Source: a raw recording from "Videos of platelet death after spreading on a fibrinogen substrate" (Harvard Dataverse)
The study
The depositors filmed blood platelets that had spread on a 100 µg/ml fibrinogen substrate, using epifluorescence. The collection was made to record platelet death after spreading, but not every platelet shown necessarily dies, and this recording was not chosen for what it shows. There is no designated control.

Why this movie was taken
One of the recordings in that collection. Flow is inferred only from the file name; its rate, direction and timing are unknown. The depositor also labelled the file 'bad', without a reason. Species, fluorescent label and any agonist are not recorded. Single panel, one channel in grey; a membrane or surface label is inferred from bright outlines, and brightness is not a known readout of calcium or viability. Field 46 x 34 µm, about 0.096 µm per pixel. 250 frames, each the mean of 2 consecutive source frames (1-500 of 500). Frame interval, real times and time since adhesion are unknown. Processing: green component of a lossy pseudocoloured AVI, 4x4 pixel averaging, one fixed contrast, no registration or bleach correction. Focus and stage drift, so whole-field blur, shifts or brightness changes are likely instrumental; the brightest areas may be saturated.

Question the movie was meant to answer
What happens, if anything, to the shape, outline and label distribution of individual platelets after spreading on fibrinogen?

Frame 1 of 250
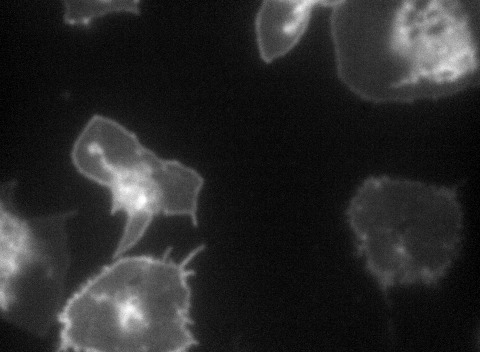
Platelets are anucleate cell fragments that bind immobilised fibrinogen through integrin αIIbβ3. In other work, outside-in signalling from that integrin drives Arp2/3-dependent actin assembly, so the platelet pushes out filopodia, fills between them with lamellipodia and flattens, while granules and the membrane-rich open canalicular system gather centrally. A spread platelet may then stay stable, retract, or die in a procoagulant way, with calcium overload, loss of cortical support, ballooning and vesicle shedding. The recording asks which of these, if any, happens here.

At the start, the platelets are already adherent and mostly well spread. The lower one is about 13 µm across, with a thin sheet, a bright central membrane mass and short filopodia along its margin, so its edge still has actin-supported protrusions. The isolated platelet is about 11 µm wide, dimmer and ruffled, with a faint trailing fibre that is probably a tether or retraction fibre. Between them and the upper cells, a compact bright body extends three separate lobes, either one unevenly spread platelet or several overlapping. The large smooth-edged cell at the top has a reticulated bright region, probably folded or internal membrane; its identity is uncertain. No platelet shows clear ballooning, though a single frame cannot establish viability.

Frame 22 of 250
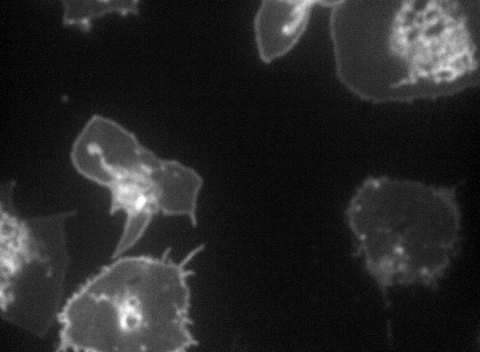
Most platelets hold their spread shapes over this interval, so adhesion to fibrinogen and the cortical actin beneath the membrane appear to balance contraction. The lower platelet keeps the same filopodia, and the three-lobed body keeps all its lobes.

Two cells do change, both at frames 11 to 12. In the isolated platelet, a hazy patch of label appears near the base of the trailing fibre from one frame to the next, then condenses into spots, while the outline stays put. In the upper-left platelet, one of two bright beads on the margin gains a dim extension of about 0.3 µm at the same moment. A small second body then brightens on another part of that platelet's margin by about frame 24. These are probably folds, blebs or attached vesicles. A blurred object sweeps past the upper-left platelet in frame 11, so something moved in the fluid just then; whether it caused either change cannot be told.

Focus improves across the field and shows more internal membrane. The large upper cell's bright region is a mesh around unlabelled gaps, and the lower platelet's central mass includes a ring around a dark core. These are probably folded surface membrane or open canalicular system around granules or dilated spaces, and should not be read as newly formed vacuoles.

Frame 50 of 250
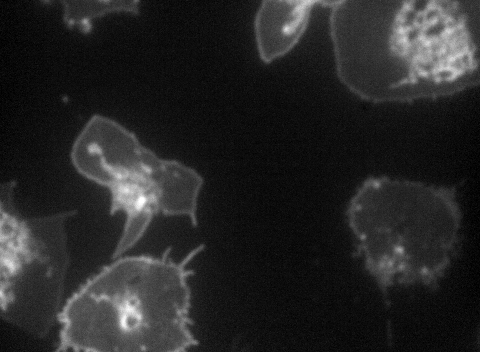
The lower, three-lobed and large upper cells remain in mechanical steady state: neither net protrusion nor retraction moves their margins. The lower platelet keeps even its individual filopodia in place and at about the same length. This suggests anchored or stabilised actin bundles rather than probing ones, although without a time scale slow turnover cannot be excluded. The large upper cell keeps the same mesh, so its gaps are lasting structures and are not swelling.

The upper-left platelet is locally active. The small body on its margin stays for many frames and then vanishes between frames 40 and 41 without the margin moving, as expected if a vesicle detached or a bleb collapsed, though neither step is resolved. From about frame 46 its larger marginal body lengthens outward by roughly a further 0.3 µm, and a dim new body appears beside the cell at the edge of the view. Limited blebbing or vesiculation is the likeliest reading, and no cell balloons as a whole.

The isolated platelet holds its outline and trailing fibre. The haze near the fibre's base resolves into a cluster of small spots, probably membrane folds or vesicles, with only slightly more label, so there is no sign yet of retraction.

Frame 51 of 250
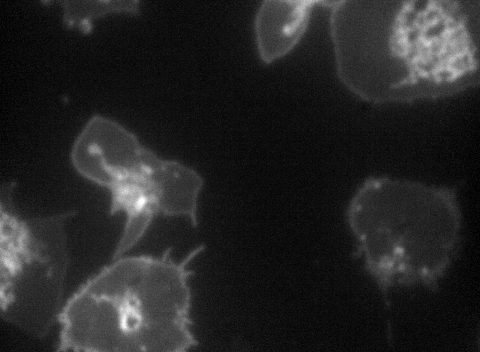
The platelets do not measurably change over this single-frame step. The lower platelet keeps its filopodia in the same places, the three-lobed body keeps its narrow lobe and bright centre, and the isolated platelet keeps its outline, trailing fibre and basal cluster of spots. Adhesion and cortical support therefore still hold the spread shapes.

The thin margins and filopodia soften across several cells at once, which points to a small focus shift rather than loss of edge membrane or actin. The large upper cell's mesh softens less, and the ring in the lower platelet's centre stays crisp. This probably means that the central membrane stands higher than the flattened sheet, as expected if granules and folded or canalicular membrane gather in a raised centre. The upper-left marginal body does not detectably lengthen within this one step.

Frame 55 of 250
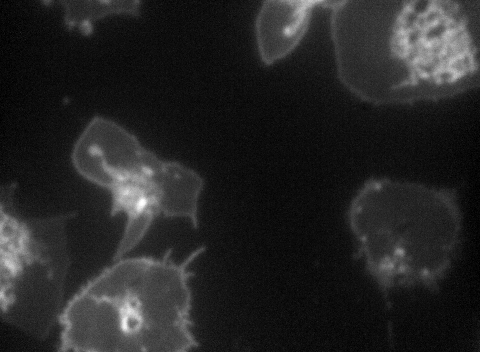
The platelets stay in the same spread state over these few frames, with no whole-cell protrusion, retraction or ballooning. All of them shift together by a fraction of a micrometre, which is stage drift rather than crawling or displacement by flow.

The lower platelet's margin and filopodia remain soft while its central ring stays crisp, and the filopodia keep their positions. That pattern still fits a focal plane raised into the central membrane better than loss of actin at the edge. The upper-left marginal body remains attached, and the isolated platelet's trailing fibre is unchanged.

The three-lobed body's narrow lobe still ends at or very near the lower platelet's edge, and neither margin buckles or is drawn out. If they touch, the contact carries too little force to deform either cell; the lobe's tapered shape probably reflects tension between its tip and the central mass, but the frames cannot show whether that tip is held by fibrinogen or by the neighbour.

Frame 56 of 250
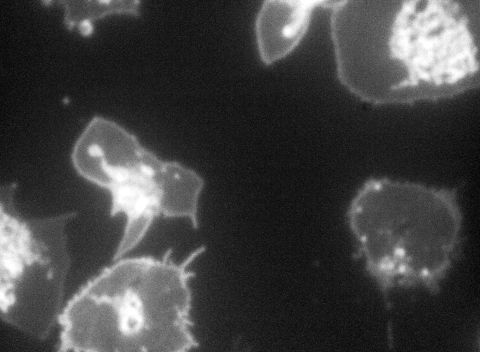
The platelets keep their spread shapes over this step, and the abrupt brightening is not a cellular response. Every cell and the empty substrate brighten together while no outline moves, which points to a change in illumination, exposure or gain. Label newly delivered by flow could also raise the whole field, but a uniform jump in one frame makes that less likely. The mesh gaps in the large upper cell and the dark cores in the lower platelet look narrower because the surrounding membrane is near saturation, so they have probably not closed.

The stronger signal shows thin structures better. The left-hand cell's faint sheet has a definite edge drawn to a pointed corner, as expected where membrane is held between adhesions. The three-lobed body's narrow lobe has two bright margins around a dimmer interior, so it is a narrow flattened sheet and not a single filopodium. The upper-left marginal spot looks rounder but no larger, so blebbing remains unproven.

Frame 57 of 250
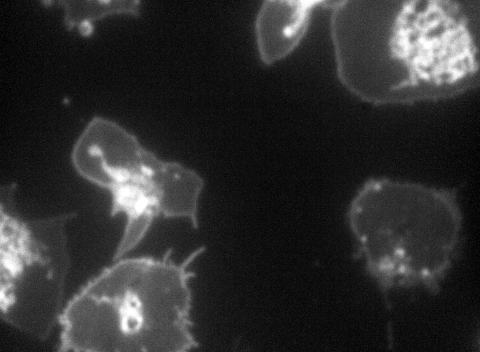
The platelets remain in the same spread state, with adhesion and cortex still holding every margin, filopodium and lobe in place. The whole field dims within one frame, so the brightest phase was a flash of illumination, exposure or gain. It does not return all the way: cells stay brighter than before the flash. The excess is about a fifth to a third in thin sheets and about 40% in most thick central masses, and it is largest in the upper-left marginal body. A plain change of gain would raise all of these equally, so label recovering or redistributing during an interruption, or a slightly different focal level, could also contribute; the movie does not say which. The step should not be read as activation.

The large upper cell's mesh gaps and the lower platelet's two dark cores show clearly again in the same places, so they had not closed. The left-hand cell's central mass also shows a mesh around dim gaps, probably the same folded or canalicular membrane packed among granules. In the three-lobed body, a continuous bright strand still links the central mass to a knob in the rounded lobe, probably a membrane fold or tubule. No platelet balloons as a whole.

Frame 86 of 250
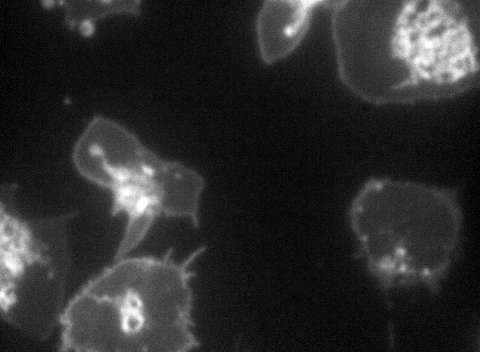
Most platelets remain in the same spread state over this longer interval. Adhesion and the cortex still hold the lower platelet's filopodia, the three lobes of the central body and the left-hand cell's pointed corner in place. Thin margins soften in several cells together and only partly recover while the central rings stay crisp, so this is focus and not actin loss. The large cell's mesh, the lower platelet's paired rings and the strand to the knob all keep their layout, which argues against rapid swelling or remodelling of these compartments.

The upper-left platelet's marginal body is now rounded with a slightly dimmer centre, about 1.5 µm across. That fits a membrane-bound bleb or attached vesicle better than a folded filopodium tip, although defocus can also make a ring. It extends by only about 0.1 µm here and does not detach. Beside the same cell, at the edge of the view, the dim body brightens and a smaller bright one joins it near frame 85. They may be further blebs, but their attachment lies out of sight and drift helps to bring them into view. In the isolated platelet, the basal spots, margin and trailing fibre hardly change.

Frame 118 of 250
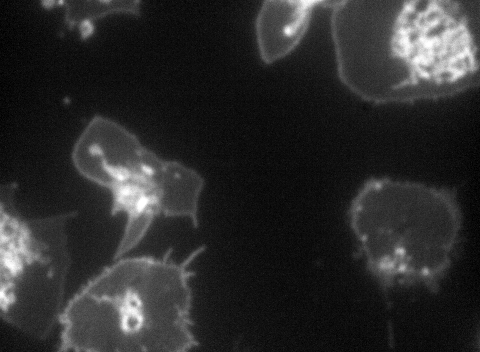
Most platelets remain in the same spread state, with adhesion and cortical actin still holding the lower platelet's long filopodium, the three lobes and the left-hand cell's pointed corner in place. Sharper focus shows that the lower platelet's margin carries closely spaced short spikes along its curved side. These are probably small actin bundles or adhesion points that hold the edge, and they persist without lengthening. The large cell's mesh and the lower platelet's paired rings also keep their layout, giving no sign of internal swelling.

The upper-left platelet keeps changing locally. Its marginal body reaches about 0.2 µm farther out while the nearby margin stays put, and it varies between a rounded ring and a tapered form, which suits a soft, attached bleb or vesicle, with focus contributing to the form. The paired bodies beside the cell also brighten. From about frame 102 a faint small body appears just outside the margin, less than 1 µm away, and holds its place; it could be a vesicle on a fine tether or one caught on the substrate. This is slow local vesiculation at most, without ballooning of the whole cell. The isolated platelet keeps its trailing fibre, again with no retraction of its outline.

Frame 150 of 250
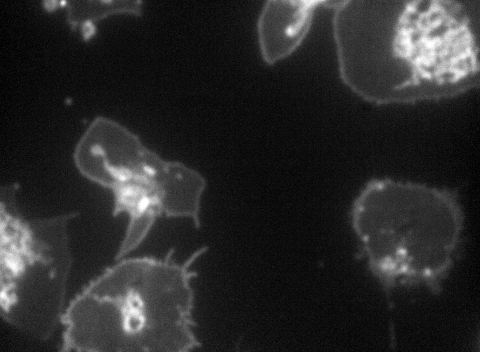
Most platelets remain in the same adherent, spread state. The lower platelet keeps its long filopodium and marginal spikes, the narrow lobe still tapers to the lower platelet's edge, and the isolated platelet keeps its trailing fibre. Internal membrane is just as stable: the large cell's mesh, the lower platelet's paired rings and the strand to the knob keep their layout. The cells shift together by a fraction of a micrometre, which is drift.

The clearest event is beside the upper-left platelet. The faint small body just outside its margin stays still until frame 127, jumps about 1.2 µm farther away by frame 129 and is gone at frame 131. That is the behaviour of a small vesicle or fragment that slips its tether or adhesion and is carried off, perhaps by moving fluid. Its origin was not seen, so budding from this cell is probable and not shown. The larger marginal body stays attached, and the paired bodies beside the cell brighten. A speck on bare substrate above the three-lobed body moves only with the drift, so it is more firmly held. In the isolated platelet, the basal spots gain label, probably more folded or vesicular membrane, while its outline stays put.

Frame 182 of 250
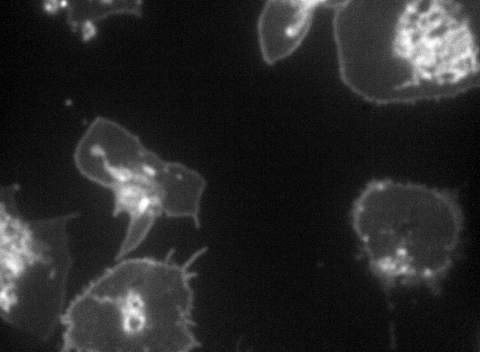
Most platelets remain in the same adherent, spread state, with no whole-cell protrusion, retraction or ballooning. The lower platelet keeps its long filopodium and marginal spikes, and the narrow lobe keeps its width and still reaches that platelet's edge, so contraction is not drawing it back toward the central mass.

Internal membrane is equally steady. In the lower platelet, a thin wavy strand still runs from the paired rings toward the margin. It is probably a surface fold or a tubule of the open canalicular system, and its unchanged course argues against centralisation of membrane over this interval. The large cell's mesh also keeps its gaps.

The upper-left platelet's marginal body is tapered and reaches only about 0.1 µm farther out, still attached, while the paired bodies beside it brighten clearly, so membrane or label goes on gathering there. The isolated platelet's basal spots also gain label and begin to merge, although neighbouring platelets are fading. Its outline and trailing fibre stay put, so this is local accumulation, probably folds or vesicles, without retraction of the cell edge.

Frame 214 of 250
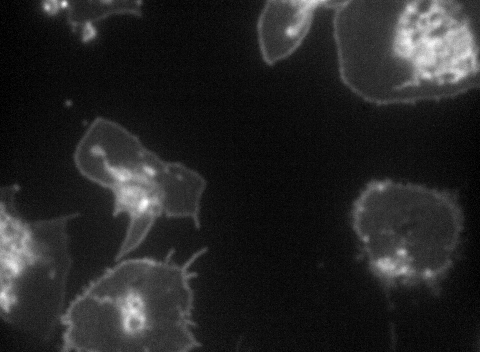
Most platelets remain in the same adherent, spread state, with adhesion and cortex still holding their margins. The lower platelet keeps its long filopodium and marginal spikes, the three-lobed body keeps its tapered lobe, and the isolated platelet keeps its outline and trailing fibre.

The central membrane of the lower and left-hand platelets blurs and partly recovers more than once, while the lower platelet's thin margin stays comparatively distinct. Earlier the margins softened while central structures stayed crisp, so this reverse pattern strengthens the view that folded or canalicular membrane sits at a different height from the flattened sheet. The rings and mesh return in the same layout, so the blurring is focus and not fusion or swelling of these compartments.

The upper-left platelet's marginal body is an angular ring with a dim centre and now reaches about 0.15 µm farther from the sheet, still attached; its inner end also begins to move outward. That suits a bleb or vesicle being slowly drawn or pushed away from the margin more than one filling with fluid. The isolated platelet's basal cluster gains label again relative to its sheet, continuing the local gathering of folds or vesicles.

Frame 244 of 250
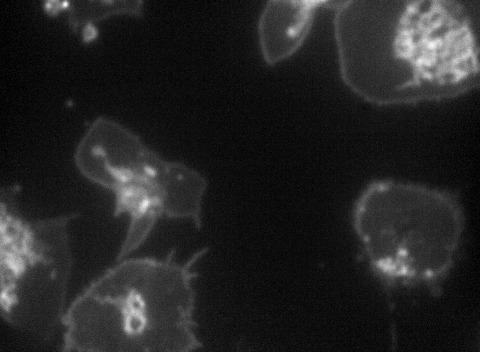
The platelets remain adherent and fully spread near the end of the recording, with adhesion and cortex still holding the three lobes, the lower platelet's long filopodium and the isolated platelet's outline and trailing fibre. Thin margins and fine spikes soften together across the cells, while the lower platelet's paired rings and the large cell's mesh sharpen in their old layout. The focus has therefore probably moved up into the raised central membrane, and the fading spikes are not actin loss. The isolated platelet's basal spots also stay crisp as its margin softens, so they probably belong to raised folds or vesicles too.

The upper-left marginal body becomes rounder and more filled along with this focus change, and its tip no longer advances. Different focal levels through a small attached bleb or vesicle could explain much of its variation in form. It does not detach, and no platelet balloons as a whole, although this stability does not prove viability.

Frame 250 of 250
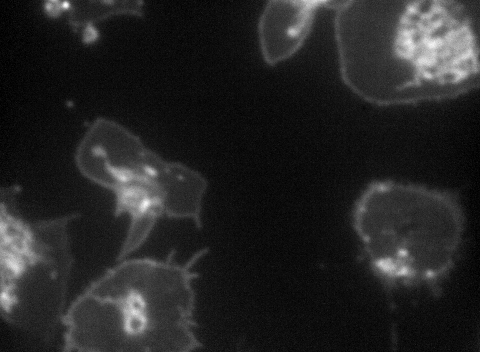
Most platelets finish the recording as they began, adherent and fully spread, with adhesion and cortical actin still holding their margins. The lower platelet's filopodia and spikes become distinct again in the same places while its paired rings soften. Focus has therefore probably returned toward the substrate, and the fading just before was not actin loss. The upper-left marginal body becomes more angular over the same change without detaching, so focus probably sets much of its apparent form.

The isolated platelet keeps its outline and trailing fibre, and its basal cluster brightens a little more in the last frame. Over the whole movie no platelet retracts its outer edge measurably or balloons as a whole, which suits a stable post-spreading state for most of them. The upper-left platelet is the exception: its marginal body has extended by more than 1 µm, and two small bodies have vanished at or beside its margin. The isolated platelet has steadily gathered label at one side. These changes make wholly fixed, inert cells unlikely in those two cases, but without a time scale or a calcium or viability readout the movie cannot say whether either is dying.

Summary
Platelets bind fibrinogen through αIIbβ3. In other work, this leads to filopodia and then Arp2/3-dependent lamellipodia (PMC7666582), and activated platelets gather their granules centrally (PMC8131365). Here the platelets were already spread at frame 1, and real times are unknown. Most kept their shape through frame 250: the lower platelet held its filopodia, the central body its three lobes, and the large upper cell its membrane mesh, so adhesion and cortex probably balanced contraction.

Two cells changed. The isolated platelet gained a patch of label beside its trailing fibre abruptly at frames 11–12; it condensed into spots that brightened and merged to frame 250, while the lower and three-lobed cells faded. Its outer edge stayed within about 0.2 µm, and only the bright rim inside it moved inward in places, by up to about 0.3 µm. The upper-left platelet began with two bright beads on its margin. One became a rounded body whose tip moved out by about 1.3 µm over the movie, and further bodies brightened beside the cell from about frame 50. A small body on its margin vanished at frame 41, and a faint one just outside it jumped away at frames 128–129 and was gone by 131. The flash at frame 56 was instrumental, but cells stayed unevenly brighter after it, for a reason the movie does not give.

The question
The movie answers it partly. Most platelets keep their shape and outline after spreading, as frames 1, 86 and 250 show for the lower platelet and three-lobed body. Label distribution changes clearly in the isolated platelet: its basal patch rises from about 1.5 to nearly 4 times its own sheet, with no measurable retraction of its edge. In the upper-left platelet the outline changes locally, as marginal bodies form and extend, and at least one small body beside it is carried off. Its origin was not seen, so shedding is probable but not shown. Focus and drift affected every cell, but these changes exceed the drift and do not follow the focus. Death is not established: no cell balloons as a whole, and no calcium or viability readout exists. In another recording of the same deposit, a spread platelet's sheet turns into an open network within a few frames; nothing like that happens here.

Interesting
First, the isolated platelet accumulates label beside its trailing fibre while its outer edge holds. Asymmetric contraction could fold membrane there, or vesicles could form or be captured; a blurred object swept past another cell as the patch appeared, so fluid movement may matter. I am sure of the accumulation, not of its cause. Label myosin IIA and actin, then test blebbistatin with focus lock and known flow.

Second, the upper-left platelet's marginal bodies extend while its neighbours' margins stay smooth or spiky. They could be early procoagulant blebs or adherent vesicles; in other work, on collagen, ballooning and spread membrane break up into microvesicles after calcium rises (PMC5459805). I am confident the main body extended, less sure that the bodies at the edge of the view belong to this cell. Annexin V with a calcium dye would separate these possibilities.

Third, the lower platelet's paired membrane rings and wavy strand keep their layout from frame 86 to frame 250. They could be canalicular membrane around granules or dilated spaces. I am confident of their persistence but not their identity. Correlative electron microscopy, granule markers and an extracellular tracer could test this.

